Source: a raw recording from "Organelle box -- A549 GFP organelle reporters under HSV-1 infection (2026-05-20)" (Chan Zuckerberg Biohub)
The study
Live human lung adenocarcinoma cells (A549), each well carrying one GFP-tagged organelle marker, were left uninfected or given mCherry-tagged herpes simplex virus 1 (HSV-1) at MOI 3 and filmed on a spinning-disk confocal.

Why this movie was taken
It is one of 16 fields from infected well C2 with the MAP4 marker; 9 uninfected fields come from well D2. The collection allows organelles to be compared with and without virus; nobody chose this field for what it shows. Four panels of one field: top left, GFP-MAP4 (microtubules), a maximum projection that may not span the whole cell depth; top right, label-free phase, one plane; bottom left, the virus's mCherry, which fills infected cells, one plane; bottom right, Hoechst (DNA), one plane. Eight frames, at 0, 3, 6, 9, 12, 15, 18 and 21 h after virus was added; cells can move, divide or detach unseen between frames. 0.349 µm per pixel. Fluorescence is shown at fixed contrast with gamma 0.7, and the brightest parts can saturate. Bleaching, drift and focus are not corrected. Fields of one well may overlap and are not independent replicates.

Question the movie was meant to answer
Do the microtubules, cell shape, nuclei and viral mCherry signal change over 21 h after virus is added, and if so when and in which cells?

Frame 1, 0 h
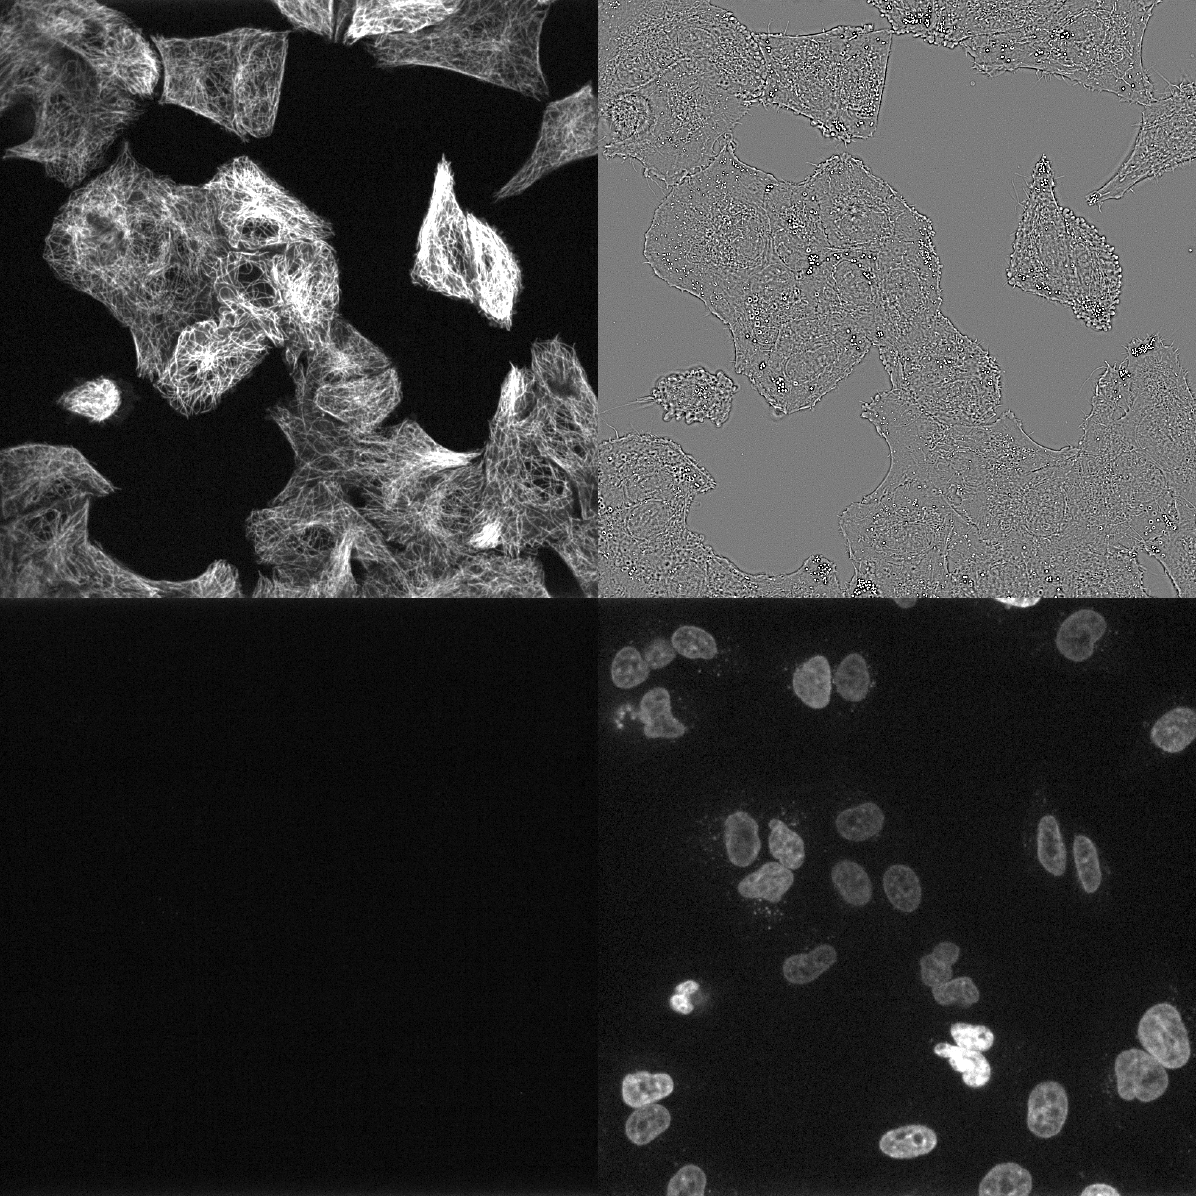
A549 cells, epithelial cells from a lung adenocarcinoma, are sitting in spread, adherent islands, and nothing here yet shows that the virus has taken over. GFP-MAP4 binds along microtubules and helps stabilise them, so it reports the tracks that carry organelles and support cell shape. From other work, incoming HSV-1 capsids ride dynein along these tracks to nuclear pores and release their DNA into the nucleus, where viral genes are transcribed and genomes copied. Later infection often reorganises microtubules, pushes host chromatin aside and rounds cells up. The series can test when these changes appear, and whether they follow mCherry cell by cell.

At 0 h mCherry is at background, as expected before viral gene expression; this does not tell us whether particles have bound or entered. Most cells hold long, curving, interlaced microtubules that skirt the nucleus and reach the flat margins. Their nuclei are mostly smooth ovals with dark, probably nucleolar, gaps in the Hoechst.

The cells already differ. MAP4 is brighter in some, probably through differing expression or cell thickness. One small, contracted cell has a bright, lobed nucleus, and a few spread cells also have lobed, bright nuclei. Stress, death or abnormal division could explain these, but infection is too recent to be a likely cause.

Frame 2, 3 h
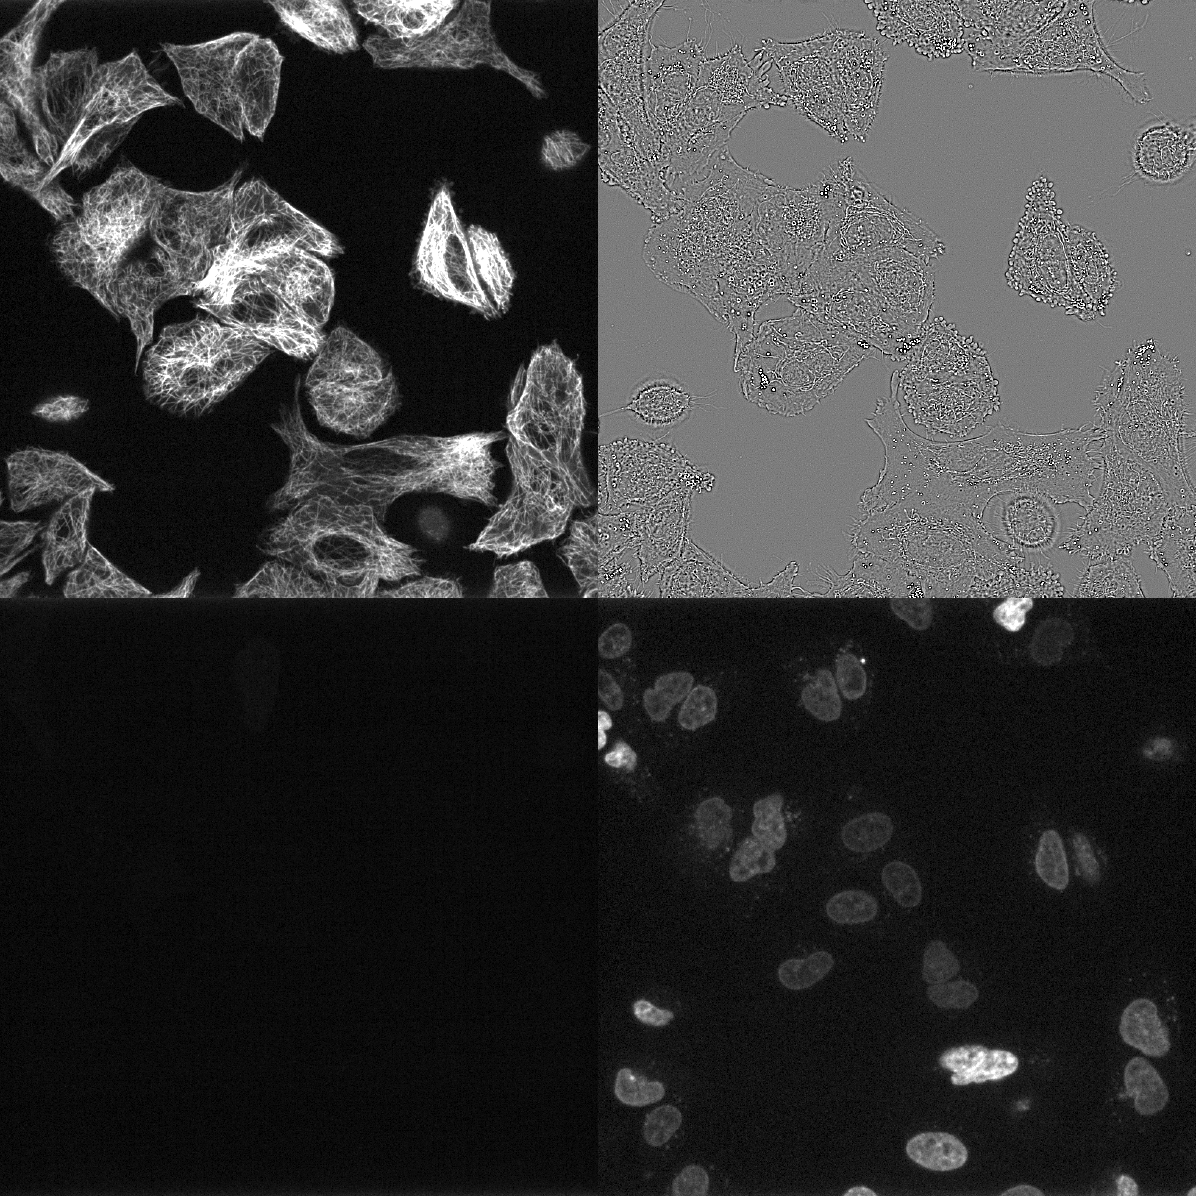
Many cells are pulling in their margins and loosening from neighbours, before most show any detectable viral protein. The central and lower islands, nearly continuous at 0 h, are now split by gaps, and one cell pair has drawn into a compact, rounded unit. Microtubules persist in most cells, with denser bundles in parts of the central island and along some retracted edges. This suggests the network is being rearranged with cell shape rather than lost.

Two cells have rounded up: a spread cell near the edge of the field and one in the lower island. Their Hoechst is weak and small, and MAP4 is short-stranded in one and diffuse in the other. Rounding lifts cells out of the plane, so this may not mean DNA loss; mitotic entry or death is also possible.

mCherry is barely above background, most clearly in one cell of the upper pair, probably the first viral expression. Retraction is much wider than mCherry. In four uninfected fields from the sister well, cells held or gained ground over these same three hours, so ordinary motility is an unlikely cause. An early effect of the virus, before its reporter is detectable, or of adding the inoculum, could each explain it.

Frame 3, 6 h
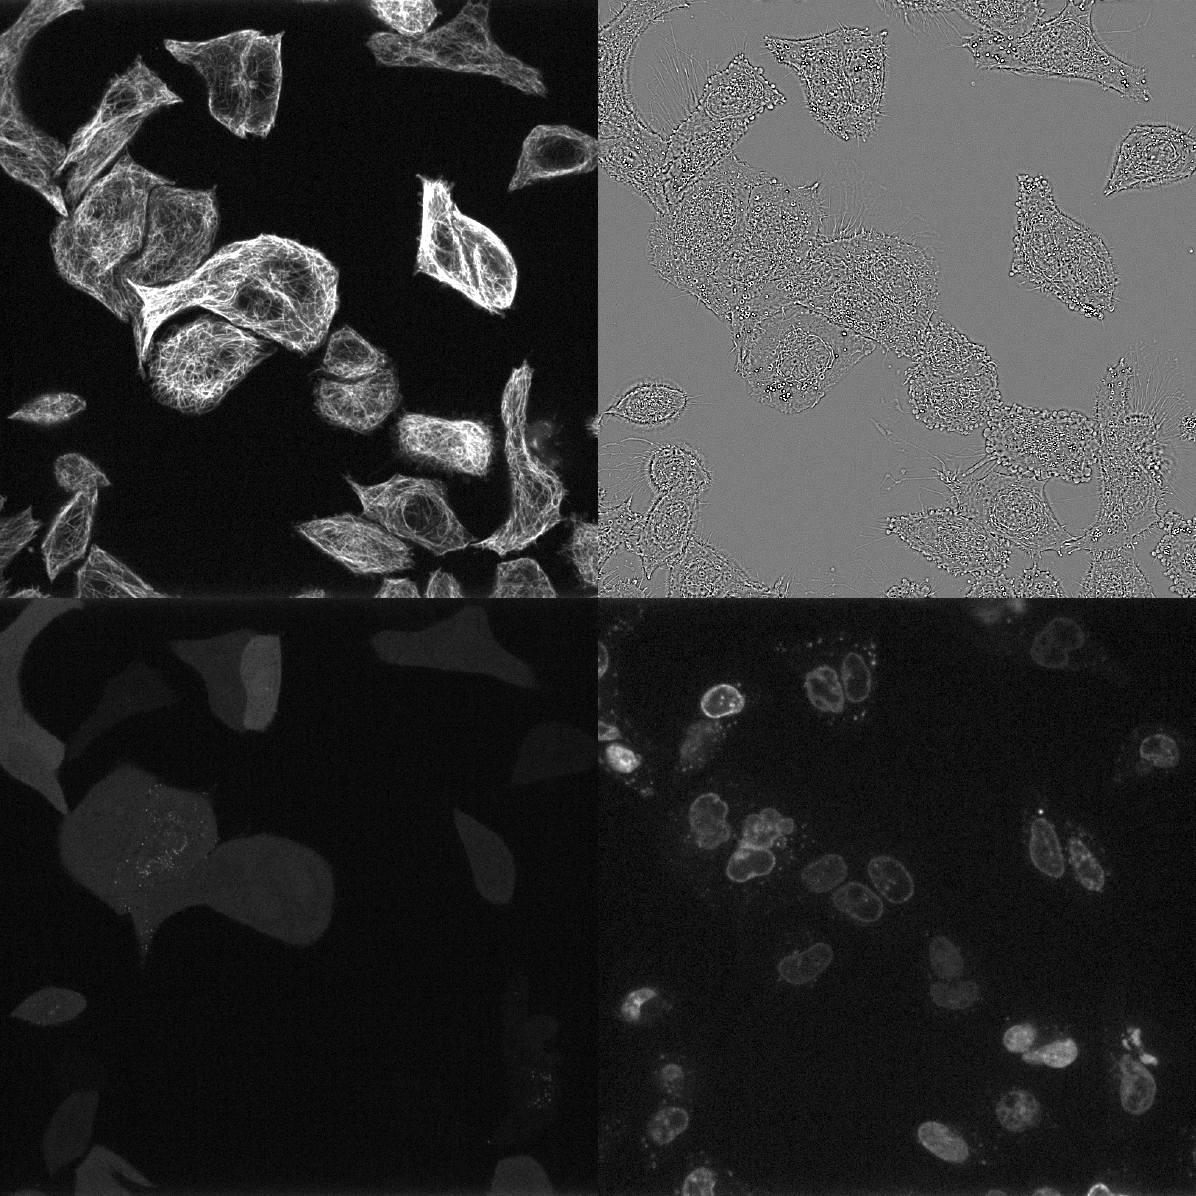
Viral gene expression has now become detectable in many cells, though unevenly. mCherry fills the upper-left cell, both members of the upper pair (one far brighter) and the central island, but is near background in most of the lower island. Differences in viral dose or in when genomes became active could explain this. Small mCherry puncta already dot the central island and one dim lower cell; they could be viral assemblies or protein in endosomes or lysosomes.

Several mCherry-positive cells, including the upper pair and central island, now have Hoechst-rimmed, paler nuclei. This fits early displacement of host chromatin by viral replication compartments, though a focus change could contribute.

Retraction continues, leaving fine fibres on the substrate, and does not track mCherry: a long, spread lower cell with little mCherry has contracted to a compact block. Microtubules remain filamentous in positive and negative cells, mostly reorganised along the new outlines. Three central nuclei that lay in separate MAP4 domains have drawn together: the dark cleft still visible at 3 h is gone, MAP4 looks continuous, and mCherry fills one outline around them. Fusion or overlap is possible.

The cell rounded at the field edge has re-spread, and the lower one probably has too, which argues against death at 3 h.

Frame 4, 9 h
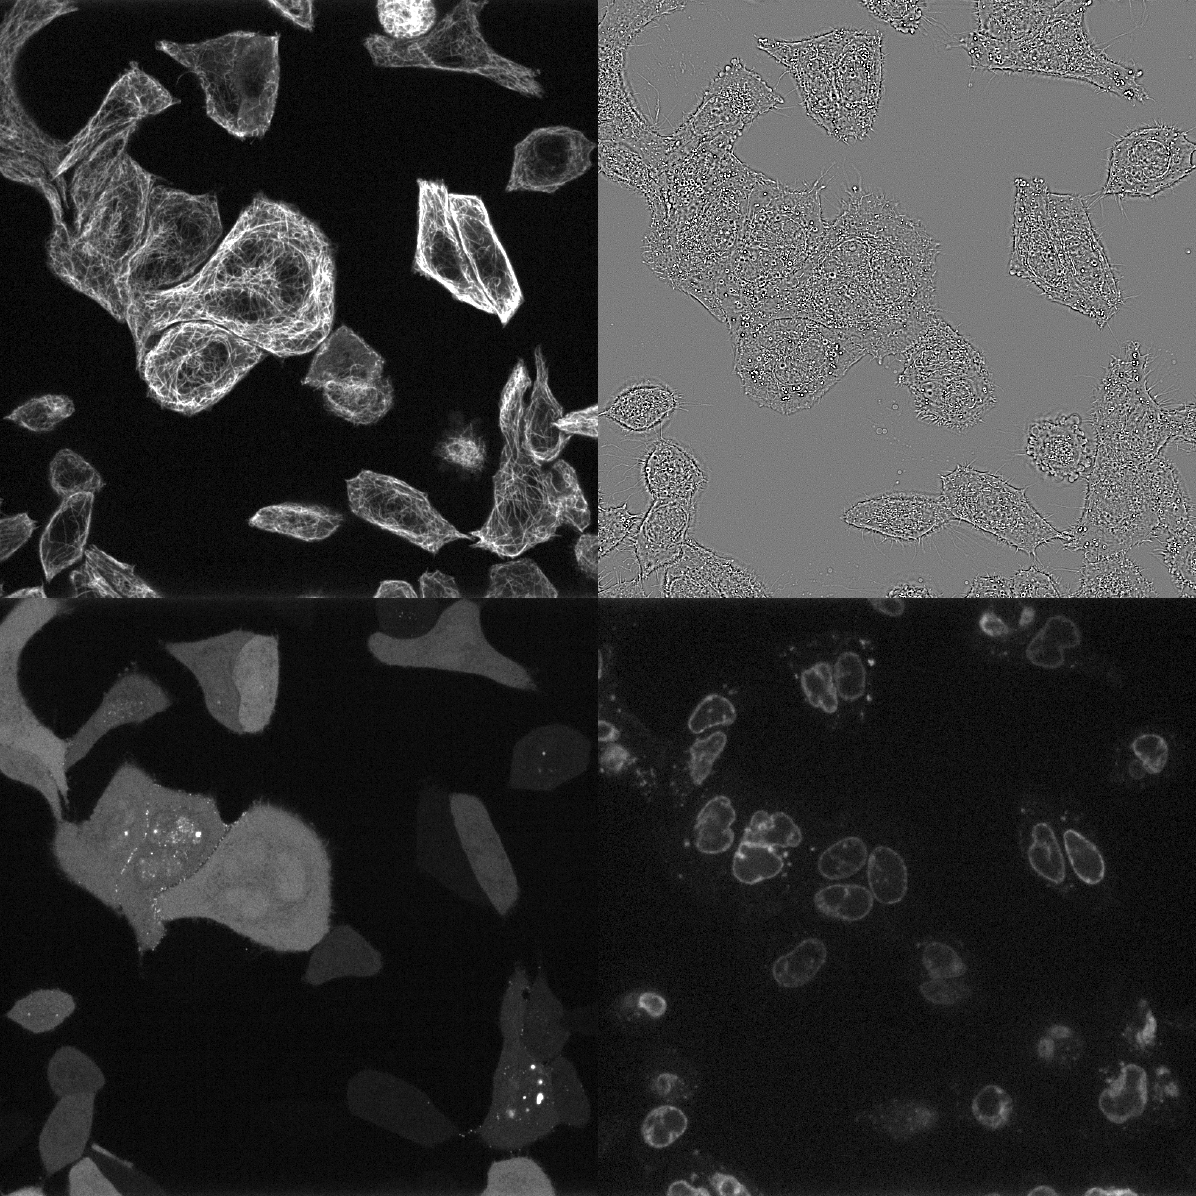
Viral gene expression is now accelerating: mCherry rises strongly in the upper-left cell and central island and becomes visible in cells that were near background, including one of the lower pair and a lower-island cell. Neighbours still differ sharply, so infection is not advancing in step. The mCherry puncta in the central island have become brighter and more numerous, some lining cell borders, and larger ones stand out in a lower cell cluster.

More nuclei, notably the right-hand pair, now show Hoechst rims around pale interiors, strengthening the case for replication compartments displacing chromatin. mCherry still fills one outline around the three grouped nuclei, now distinct from the dimmer neighbour, favouring shared cytoplasm.

Microtubules are redistributing, and two cells are losing them. MAP4 filaments bundle peripherally in the central island. In the brighter member of the upper pair and the mCherry-positive member of the lower pair, most filaments have given way to diffuse MAP4, while the mCherry-negative partner in the lower pair keeps a dense network. This contrast between neighbours fits an effect of infection; in other cells the viral protein ICP0 dismantles microtubules once it reaches the cytoplasm (PMC2882321), but MAP4 release alone would look similar. The compact block has rounded up without detectable mCherry, so rounding still does not require visible reporter.

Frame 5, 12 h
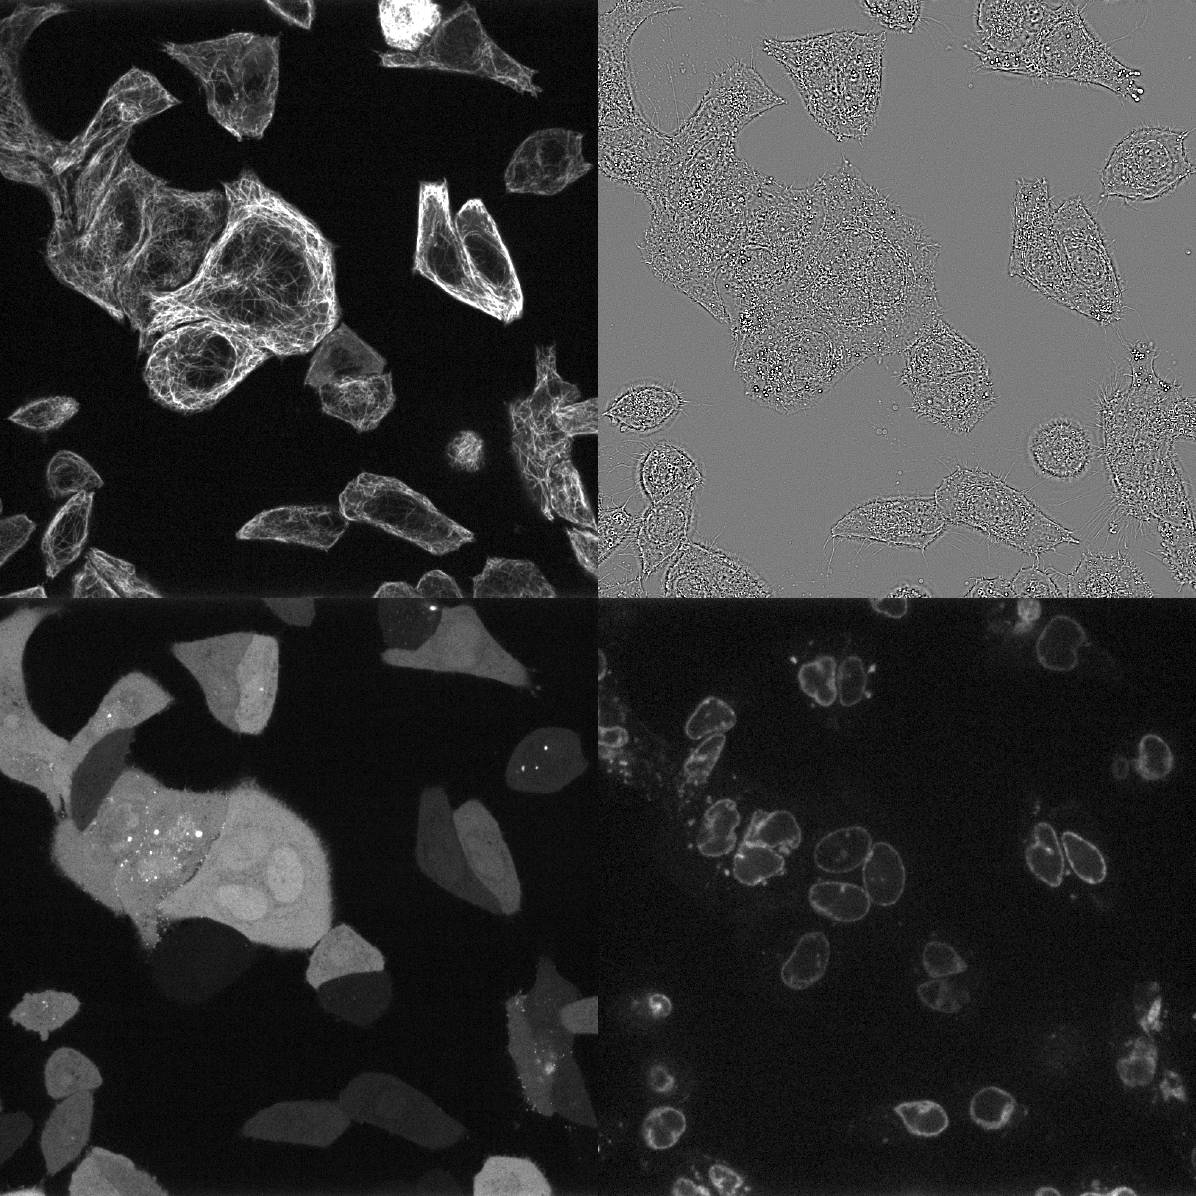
Viral expression now spans nearly every cell, still out of step: mCherry climbs in the central island and in one member of the lower pair, while its partner, the cell just below the island and the left of the two elongated lower cells are only now dimly positive; the right one, faint at 9 h, remains dim. In the cell holding three grouped nuclei, mCherry is roughly a fifth brighter in two nuclei than in the cytoplasm, and the nuclei look larger. This would fit replication compartments expanding, with reporter entering or being retained in the nucleus, though focus could contribute. The elongated upper-left cell and the brighter lower-pair member also have mCherry-enriched nuclei, so this is not peculiar to the multinucleate cell.

That multinucleate cell's MAP4 mesh has thinned over the nuclei, leaving long filaments and a dense rim. The dim cell below it has a similar rim and a pale, Hoechst-edged nucleus, so mCherry brightness is a poor guide to these changes.

In the lower pair, the newly positive member keeps its filaments while the brighter one stays diffuse, so loss of the network is settling in there rather than flickering. In the upper pair, some coarse strands show again across the brighter cell, so its loss at 9 h was not complete. The rounded cell remains rounded, now smooth-edged, without detectable mCherry, while the left elongated cell has spread, showing contraction is not uniform.

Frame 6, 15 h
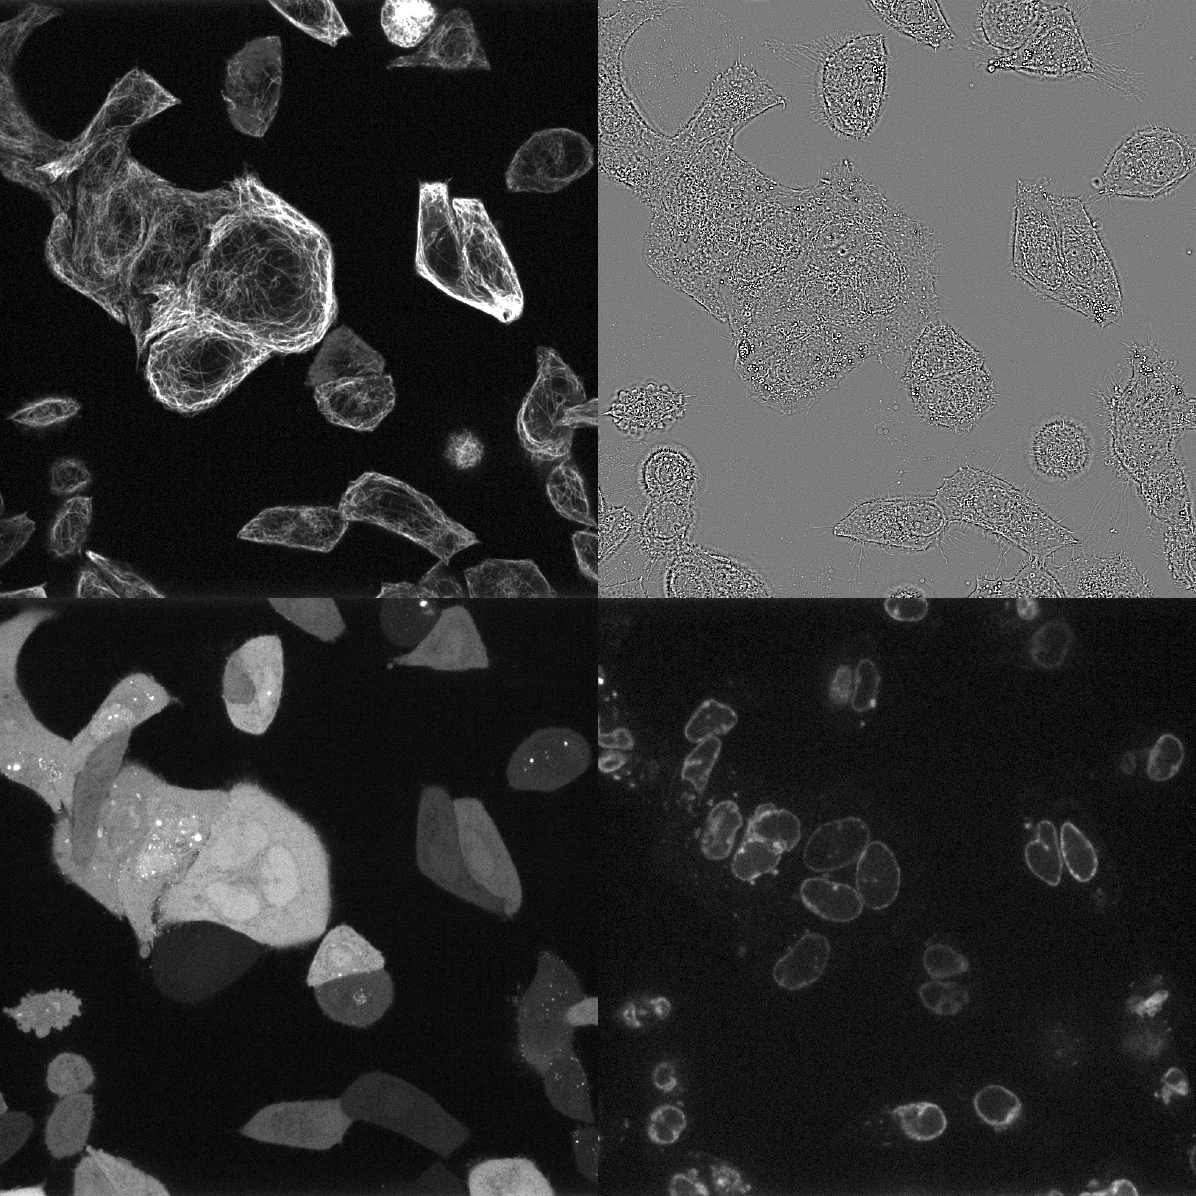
Late infection is now changing whole-cell shape in several mCherry-positive cells. The upper pair has drawn into a compact unit, leaving long retraction fibres where its dimmer member was spread; its MAP4 is mostly diffuse with a few strands, and that member's nucleus looks small and evenly stained. The upper-right spread cell has also contracted. A small mCherry-positive cell on the left is now covered in blebs, with its DNA in two rim-bright lobes. It was already blebbed and lobed at 0 h, and it keeps mCherry and MAP4 filaments, so this shows contractile stress more than death, and its membrane has not grossly ruptured.

In the cell with three grouped nuclei, all three now exceed the cytoplasm in mCherry, strengthening the case for nuclear entry or retention of reporter. Its MAP4 rim has closed into a rounder ring around the nuclei. Puncta in the neighbouring island cells persist in clusters near the nuclei, possibly in a trafficking or assembly compartment.

In the lower pair, the late member has brightened and gained a punctate cluster at its nucleus while keeping filaments. The ringed cell below the island remains barely positive, and the rounded cell is unchanged, so neither rim formation nor rounding needs strong mCherry.

